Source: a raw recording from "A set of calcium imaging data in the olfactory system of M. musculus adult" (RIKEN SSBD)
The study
In vivo two-photon GCaMP imaging of the adult mouse olfactory system (sensory neuron cell bodies, their axon terminals in glomeruli, and mitral/tufted cells), comparing activity during nasal airflow and during odors at several dilutions.

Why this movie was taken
It is one trial of a concentration series that includes acetophenone at several dilutions, guaiacol and a blank; this one is acetophenone 1:900 (inferred from the file label). The mouse is living and tracheotomized, with artificial sniffing, one cycle per 0.6 s (inferred). GCaMP3 is in mitral/tufted cells, probably their dendrites in glomeruli (inferred). Both panels show the same 505 x 24 µm strip, 0.66 µm per pixel. Top: fluorescence in gray, fixed contrast. Bottom: dF/F against the mean of 48-53 s, blurred 4 µm: black no change, red +30%, yellow +80%, white +150% or more, blue -25%, cyan -50%. 198 frames, 0.111 s apart, each the mean of 3 scans, cover 48.0-69.8 s of a 73 s recording. Stimulus times are not recorded; odor onset at about 55 s is inferred and its end is unknown. Motion and bleaching are uncorrected, so shifts of the narrow strip can mimic signal changes.

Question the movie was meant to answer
Does fluorescence along the strip change during the odor trial and, if so, where, when and in which direction?

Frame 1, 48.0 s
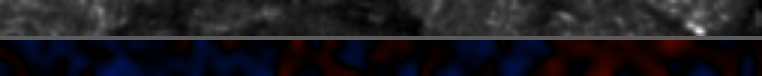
Mitral and tufted cells are the olfactory bulb's output neurons. Each usually sends one apical dendrite into a single glomerulus, where its tuft receives glutamate from sensory axons that share one odorant receptor. Periglomerular and short-axon cells inhibit the same circuit, so an odor can excite some glomeruli while suppressing others. GCaMP3 reports calcium entering these cells through voltage-gated channels and glutamate receptors; it follows spiking and dendritic depolarization with a lag of some hundreds of milliseconds. Because the mouse is tracheotomized, artificial sniffing sets nasal airflow independently of breathing. Airflow alone can drive many sensory neurons mechanically, so the baseline is probably an already active circuit onto which acetophenone will be added.

The strip crosses several patches of fine, mottled fluorescence separated by dimmer gaps, which fits dendritic tufts in neighbouring glomeruli, though the narrow strip cannot outline whole glomeruli. One small cluster is much brighter, perhaps a thick dendrite or a cell with high GCaMP3 or resting calcium. Before the inferred odor onset, the tufts sit near their baseline: dF/F shows only weak, scattered rises and dips, with slight rises commoner around the brighter end. These may be ongoing sniff-driven activity, noise or small movement; one frame cannot separate them.

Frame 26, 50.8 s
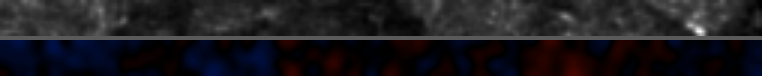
The mitral/tufted tufts swing around their baseline once per artificial sniff, with no sustained change before the inferred odor onset. In the tuft-rich patch farthest from the brightest cluster (the far tuft), calcium signal peaks at about +9-10% near 48.8, 49.4, 50.0 and 50.6 s and falls to about -5 to -8% near 48.5, 49.1, 49.7 and 50.3 s, a steady 0.6 s cycle. By 50.8 s it is close to baseline again.

The next patch and the tissue near the brightest cluster swing together with it but less, while a dim stretch in the middle of the strip barely swings. A shared drive of uneven strength is therefore more likely than independent noise. Airflow could be exciting sensory neurons mechanically, with their glutamate release producing rhythmic calcium entry in the tufts. Small axial movements locked to the airflow could look similar, although the dendrites hold their lateral positions to about 0.1 µm. Either way, an odor response must outlast or exceed this rhythm.

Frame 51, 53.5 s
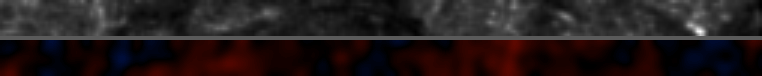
The mitral/tufted tufts keep swinging once per 0.6 s sniff, but the rhythm now rides on a slight sag in the far tuft. Its lows deepen from about -7% at 51.5 s to -11% at 52.7 and 53.3 s, while its highs shrink from about +7% at 51.2 s to only +1% at 53.5 s. The middle patches do not sag and are mildly raised at 53.5 s; the region around the brightest cluster falls to about -12% at 53.3 s.

The dip at 52.6 s fills the far tuft and stops near its edge, while part of a dim gap stays slightly up. That favours calcium falling within one glomerulus's tuft over a uniform loss of signal, perhaps as sensory input ebbs between sniffs or local inhibition strengthens. Axial movement could also affect patches unequally. The mild rise at 53.5 s lies within the earlier range, so it is not evidence of an odor response.

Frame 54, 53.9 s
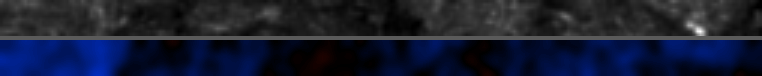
The mitral/tufted tufts swing from slightly raised to below baseline within about 0.3 s, half a sniff cycle, again before the inferred odor onset. The mild rise in the middle patches is still there at 53.6 s and gone by 53.8 s. The far tuft falls from about baseline at 53.6 s to -12% at 53.9 s, with weaker dips toward the brightest cluster, and that dip again ends near the patch edge, as at 52.6 s.

The repeat suggests that this glomerulus's tuft is among the most strongly modulated, probably losing airflow-driven sensory glutamate between sniffs while local inhibition helps calcium fall. A loss of about 10% in 0.2 s does not require unusually fast indicator decay if a good part of the resting signal is activity-driven, so axial movement is possible but not needed. Odor-evoked suppression is unlikely this early, because the dip matches the preceding sniff lows in size and timing.

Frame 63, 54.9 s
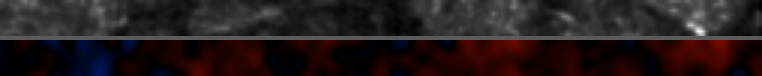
The mitral/tufted tufts go through about one and a half sniff cycles around baseline, with no lasting shift just before the inferred odor onset. They recover from the 53.9 s dip, rise across most of the strip by 54.1-54.2 s, fall again by 54.4-54.5 s, and are raised again at 54.8-54.9 s, most in the middle patches and around the brightest cluster. Successive lows and successive highs lie 0.6-0.7 s apart, which matches the sniff cycle.

Each sniff probably brings a pulse of mechanically evoked sensory glutamate, then inhibition. The far tuft again falls most, to about -11%, and turns first: it peaks at 54.8 s and is already falling at 54.9 s, when the cluster region is just reaching its high. Such small timing differences could reflect glomerulus-specific sniff phases, though one cycle is weak evidence. Its fall after 54.1 s takes 0.3-0.4 s, slow enough for GCaMP3; axial movement locked to airflow stays possible. The 54.9 s rise barely exceeds earlier highs, so it is not yet an odor response.

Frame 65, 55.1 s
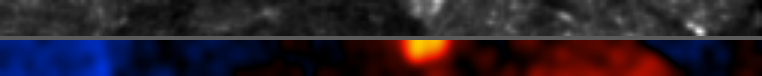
Acetophenone is probably beginning to drive selected mitral/tufted tufts: at 55.1 s, close to the inferred odor onset, calcium jumps in two places. At the edge of a middle patch, a spot about 30 µm wide goes from near baseline at 55.0 s to roughly +60-70%, far above the earlier swings. A second patch, about 80-90 µm wide and thus glomerulus-sized, rises by about 10-20%, up to a sharp oblique border beside the brightest cluster, which stays slightly below baseline.

Sensory axons carrying receptors sensitive to this odor probably release glutamate together, depolarizing the dendrites that share their glomerulus. The spot meets the strip's edge, so it may be part of a larger active tuft.

The far tuft falls to about -13%, no deeper than its recent sniff lows, and a dip was due, so this is not yet odor-evoked inhibition. Opposite changes in neighbouring patches and stable dendrite positions argue against movement alone, but persistence over the next frames must confirm the response.

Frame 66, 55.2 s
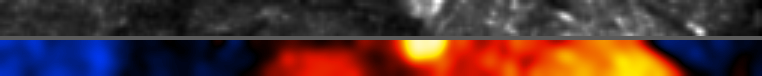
Acetophenone has very probably recruited several glomeruli by now, because calcium in the mitral/tufted tufts keeps climbing within one frame instead of turning back as the sniff swings did. The early spot rises to about +110% on average, and the glomerulus-sized patch goes to about +55-75%, still stopping at the same oblique border. The tissue between them, near baseline at 55.1 s, reaches about +35%, and a third patch about 55-60 µm wide, on the far-tuft side of the spot, rises to about +30%. A strip beside the spot stays below +10%.

These staggered starts could reflect glomeruli whose receptors differ in sensitivity to the odor, so that weaker sensory drive crosses threshold later; GCaMP3's slow rise may exaggerate the lag. Fine dendrites brighten in place, which argues against movement. The brightest cluster lies slightly below baseline. The far tuft slips a little further, to about -15%, just past its usual sniff low, so odor-evoked suppression there is possible but unproven.

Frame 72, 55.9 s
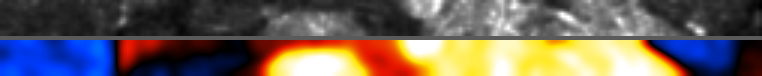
Acetophenone now holds a mixed response for more than one sniff: some mitral/tufted tufts are strongly excited while others are suppressed. Calcium in the excited tufts climbs in two steps. It rises quickly to 55.3-55.4 s, sags slightly at 55.5-55.6 s, then rises again to 55.9 s, when the third patch's core and a thin process crossing the large patch reach about +150%. The steps lie roughly 0.6 s apart, so each artificial sniff probably delivers a new pulse of sensory glutamate before the GCaMP3 signal from the last has decayed, and the signals add up.

The far tuft, instead of rebounding as in earlier sniffs, sinks smoothly to about -23% and loses its sniff swing; tissue just past the oblique border reaches about -16%. Both ongoing activity and airflow-driven input therefore seem silenced there. Periglomerular and short-axon cell inhibition could do this, but so could weaker glutamate drive, for example if the odor inhibits that glomerulus's receptors. In other mouse work, suppressed mitral/tufted calcium nearly always came with reduced glutamate (PMC8059884). The sharp edge, beside tissue raised by about +20-30%, and the lost swing make movement an unlikely main cause.

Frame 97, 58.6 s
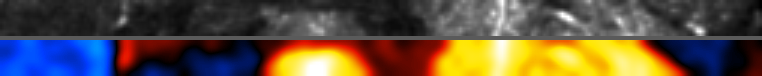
Acetophenone is still exciting most of the recruited mitral/tufted tufts once per sniff, but glomeruli now diverge in how they sustain the response. The large patch swings between about +80 and +125%, with highs near 56.5, 57.1, 57.7 and 58.3 s, and the third patch's core stays near +150%, as does the thin process, probably a dendrite, that crosses the large patch. Pulsed sensory input thus continues at the 0.6 s rhythm. The early spot does the opposite: it falls from about +140% at 55.9 s to +90% by 56.7 s and +50% by 57.3 s, and nearly merges with its surroundings by 58.6 s. A late pulse in it, at 57.5 s, peaks about 0.2 s before the neighbours' next high.

Because neighbouring tufts stay active, odor has probably not ended. The first glomerulus to respond may have sensitive receptors whose axons adapt sooner, or it may recruit stronger local inhibition.

Suppression diverges too: the far tuft holds at about -25% with almost no sniff swing, while tissue around the brightest cluster, lowest near 56.2 s at about -20%, mostly recovers by 57.7 s and swings again with the sniffs.

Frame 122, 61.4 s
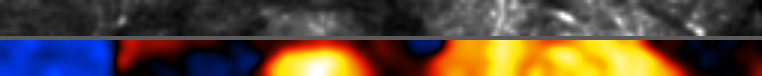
Acetophenone's excitation holds steady sniff after sniff, then begins to fail within a single one. Calcium in the large patch reaches similar highs at 59.5, 60.1 and 60.7 s, about +105-130%, but the pulse due near 61.3 s is much weaker in the part away from the oblique border, about +75% where +115% was usual. So abrupt a loss after ten sniffs fits a drop in odor delivery better than gradual adaptation or bleaching, though one sniff cannot settle it. The third patch's core is still near +135-150%. Over many sniffs, tufts beside the oblique border peak about 0.06 s before the rest of the large patch and the third patch, so each glomerulus keeps its own sniff phase.

The early spot, the first glomerulus to respond, slips slightly below baseline from 59.7 s while its neighbours stay excited; its sensory axons may have adapted, or local inhibition now exceeds its drive.

The far tuft remains suppressed near -25%, easing to about -20% at 61.4 s. A thin process just beyond its edge, probably a dendrite, instead stays raised and pulses with each sniff, so the suppression remains spatially confined.

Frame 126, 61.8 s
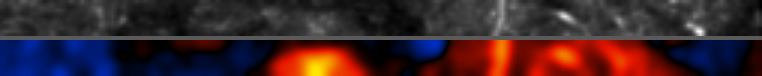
Acetophenone's drive has probably stopped or dropped sharply, because calcium in all the excited mitral/tufted tufts now falls together and without pause. The large patch goes from about +60-100% to mostly +15-25%, with its bright process near +45%. The third patch's core falls from about +135% to +70%, and the thin process beside the far tuft returns to baseline. The signal at least halves in 0.3-0.4 s, which fits GCaMP3 decay once sensory glutamate release falls. No new sniff-linked rise has appeared by 61.8 s, although one was nearly due, so odor offset now looks much likelier than slow adaptation.

The far tuft moves the other way: it is still near -20% at 61.7 s, then eases to about -11%, perhaps as lateral inhibition lifts, its sensory drive returns or the next airflow pulse arrives. The early spot, already just below baseline, deepens to about -12%; this first-responding glomerulus may be adapted or still inhibited. These opposite changes argue against general dimming, but the next sniff must confirm offset.

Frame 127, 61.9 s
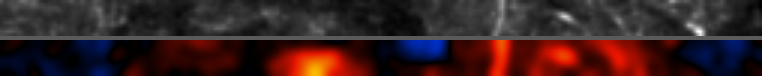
The far tuft rebounds out of suppression: its calcium signal climbs from about -11% at 61.8 s to near baseline at 61.9 s, with a weak dip left near its inner edge. It never came above about -20% at any sniff high while the odor response was held. The tissue between it and the third patch also turns from slightly low to about +5%. A sniff pulse was due, so airflow is probably driving these tufts again as acetophenone's suppressive effect lifts. The step is far smaller than the one-frame jumps seen at odor onset, so GCaMP3 can follow it; lasting recovery needs more sniffs.

The excited mitral/tufted tufts do not share this rebound. The third patch's core slips to about +55%, and the large patch and its bright process fade further, which supports odor offset: air without effective odor would leave their calcium to decay. The early spot sinks to about -14%, and tissue near the brightest cluster stays mildly low, so release from suppression is local.

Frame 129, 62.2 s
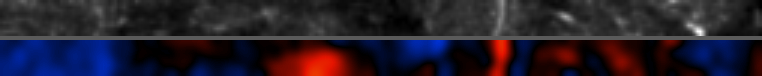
The far tuft falls again instead of holding its rebound, as a tuft following the sniffs would: its calcium signal slips below baseline by 62.1 s and reaches about -12% across the patch at 62.2 s, again ending near the patch edge. The low at 61.6-61.7 s, the high at 61.9 s and this new fall fit the 0.6 s sniff cycle, and similar dips occurred before odor. The tuft is probably returning to airflow-driven swings, perhaps with some suppression remaining.

The excited mitral/tufted tufts keep losing calcium without a sniff-linked rebound, which further supports odor offset. The third patch's core falls from about +55% to +30%, and much of the large patch nears baseline. Its bright process fades somewhat more slowly, staying near +25%, perhaps because this dendrite clears calcium more slowly or still receives input. Tissue flanking it dips slightly below baseline, possibly from the sniff low or lingering inhibition.

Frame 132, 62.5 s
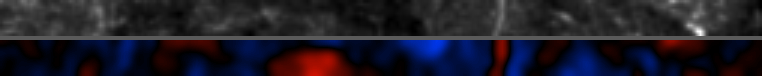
The far tuft is back to swinging with the sniff rhythm. Its calcium signal reaches its low at 62.3 s, about -17% across the patch, then climbs through 62.4 s to near baseline at 62.5 s. That is about 0.6 s after the 61.9 s high, so airflow is probably driving it again and the sustained odor-evoked suppression has largely lifted. Airflow-locked axial movement alone would hardly explain why the swing was nearly absent during the odor response.

The formerly excited mitral/tufted tufts behave differently. The third patch's core falls from about +30% to +20%, and the bright process narrows and fades to about +10%; the core's fall nearly stops at 62.5 s, perhaps as the sniff pulse arrives. Much of the large patch slips just below baseline, to about -4 to -8%, and keeps sinking while the far tuft rises. It may be entering a post-odor undershoot, through lingering inhibition, sensory adaptation or after-hyperpolarization. The early spot stays near -15%, so the first glomerulus to respond is also furthest below baseline.

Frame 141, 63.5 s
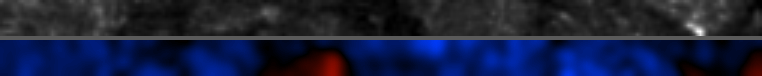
Two groups of glomeruli have now parted ways: those suppressed by acetophenone follow the sniff rhythm again, while the strongly excited large patch sinks into a steady undershoot without it. The far tuft dips to about -9% at 62.8 s, climbs to about +8% across its width by 63.2 s and is at about -9% again at 63.5 s. Tissue around the brightest cluster rises and falls with it. Highs about 0.6 s apart since 61.9 s fit airflow-driven glutamate pulses no longer held down.

The large patch slides to about -10 to -14% with no rise at the 63.2 s high, although it swung with the sniffs before odor. Its airflow-driven input therefore seems to be missing: its sensory axons may be adapted or presynaptically inhibited, or its mitral/tufted cells hyperpolarized. Bleaching alone would neither spare the tufts that regain baseline nor abolish a swing. The bright process reaches baseline by about 62.8 s and then sinks with its surroundings. Only the third patch's core remains raised, by about +10-15%, so its calcium is the slowest to recover.

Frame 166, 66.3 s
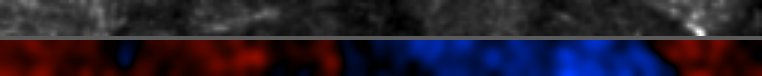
The glomeruli suppressed by acetophenone have regained sniff-linked calcium swings, while the strongly excited large patch stays in its undershoot. The far tuft, the tissue between it and the third patch, and the region around the brightest cluster peak together at every sniff, near 63.7, 64.4, 65.0, 65.6 and 66.2 s, and fall between. The far tuft's highs, about +6 to +11%, match those before odor, so its airflow drive looks restored; the highs around the cluster, up to about +14%, slightly exceed theirs, and rebound after inhibition may add to them.

The large patch shows no such swing. It deepens slowly beside the oblique border, from about -12% to -15%, deepest near -20%, and holds at about -9 to -11% farther away, without clear recovery some 4-5 s after the probable offset. That is too long for GCaMP3 decay, and focal drift or bleaching would not remove the sniff rhythm, so its sensory axons may be adapted or presynaptically inhibited, or its mitral/tufted cells hyperpolarized. The third patch's core shrinks to a narrow residue near +15%, almost recovered.

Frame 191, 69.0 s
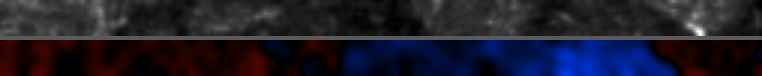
The large patch is still in its post-odor undershoot about 7 s after the probable offset, but its parts now differ. Next to the oblique border, the mitral/tufted dendrites stay near -15%, deepest about -20%, at every sniff phase. The portion farther from that border eases from about -9% to -3% at 66.7-66.8 s, sinks to about -9 or -10% by 67.7 s and eases again to -5% at 68.6 s. Airflow is probably reaching this portion again, weakly, while the rest may have adapted or presynaptically inhibited sensory axons, or hyperpolarized cells. The two portions also switched on one frame apart and meet at a dim gap, so they probably belong to different glomeruli.

The far tuft swings every sniff, with highs of about +11-13% near 66.8, 67.4, 67.9 and 68.6 s and lows of -2 to -7% between, together with tissue around the brightest cluster. This regular cycle fits airflow drive. The third patch's narrow residue stays slightly raised through those lows, then nearly fades by 69.0 s.

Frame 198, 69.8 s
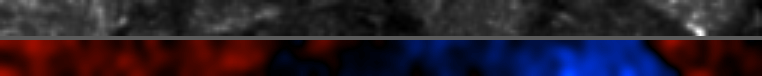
The glomeruli that acetophenone suppressed complete one more sniff-linked swing, while the border side of the large patch ends the movie still in its undershoot. The far tuft, the tissue beyond it and the region around the brightest cluster rise together to about +10% at 69.1 s. The far tuft falls to about -7% by 69.5 s and regains about +10% by 69.8 s, whereas the cluster region only returns to near baseline before a weaker rise. Highs about 0.6-0.7 s apart fit airflow-driven glutamate pulses, and the swings are as large as before odor.

Beside the oblique border, the mitral/tufted dendrites stay near -15% throughout, deepest about -20%, with no sniff swing, about 8 s after the probable offset; farther away, the undershoot is shallower and eases at the highs. This persistence fits adapted or presynaptically inhibited sensory axons, or hyperpolarized cells. Slow focal drift or local bleaching could add to the dimming but would not abolish the swing, and recovery lies beyond these frames.

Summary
Mitral/tufted dendrites receive glutamate from sensory axons in glomeruli, while local interneurons inhibit them; GCaMP3 reports the resulting calcium. From 48.0 to 55.0 s the tufts swing weakly around baseline with the 0.6 s sniff cycle, probably through airflow-driven input.

At 55.1 s, near the inferred acetophenone onset, calcium jumps in a small spot and in the large patch, and a third patch follows at 55.2 s. They reach about +80 to +150% by 55.9 s and then pulse with every sniff. The spot fades by 58.6 s and dips below baseline from 59.7 s, while the other two stay high until about 61 s. The far tuft sinks to about -25% and nearly loses its sniff swing until about 61.7 s. Lateral inhibition or reduced sensory drive could explain this; in other work, such suppression usually came with less glutamate (PMC8059884).

The sniff pulse due at 61.3 s is already weak, and excitation collapses by 62.5 s, suggesting odor offset. The far tuft then resumes its swings, the third patch nears baseline, and the large patch enters an undershoot that lasts to 69.8 s beside its border.

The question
Yes: fluorescence changes during the trial, in both directions and in distinct places. The third patch and the large patch, which ends at an oblique border beside the brightest cluster, rise from 55.1-55.2 s and stay high to about 61 s. The far tuft is low over nearly the same period, and tissue around the brightest cluster dips more weakly and briefly. Compare 54.9, 61.4 and 62.5 s; 69.8 s shows the late undershoot.

The movie answers where, when and in which direction clearly for the strong excitation and for the far tuft's suppression. In the blank trial of the same strip, the far tuft neither drops nor loses its swing, and the other patches show no jump; only slow changes of 10-20% appear, including a dip around the brightest cluster. The weak dip there is therefore less certain in this trial. Exact latency stays unknown without stimulus times, and sizes are lower limits because the detector offset remains.

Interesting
1. The large patch undershoots by about 10-15% after excitation and loses its sniff swing, for at least 7 s beside the oblique border. The lost swing makes focal drift or bleaching an unlikely main cause. Sensory adaptation, presynaptic inhibition or hyperpolarized mitral/tufted cells remain possible. The 1:2700 trial repeats it, but at 1:100 the border part regains baseline and its swing, so strong excitation alone does not predict it. Image sensory terminals or block GABA-B receptors.

2. The early spot responds first, fades while its neighbours stay active and ends near -15% just after the odor. It may belong to a sensitive glomerulus that adapts quickly or recruits strong inhibition. The 1:100 and 1:2700 trials show the same time course; the glomerular identity is uncertain. Image whole glomeruli and their sensory terminals across dilutions.

3. The far tuft loses its sniff-linked rebounds early in the odor and regains them after 61.7 s, so acetophenone gates its airflow-driven input. I am fairly sure of the gating, less of whether inhibition acts in the bulb or at the receptor. Image glutamate release and sensory terminals there, and silence periglomerular or short-axon cells.

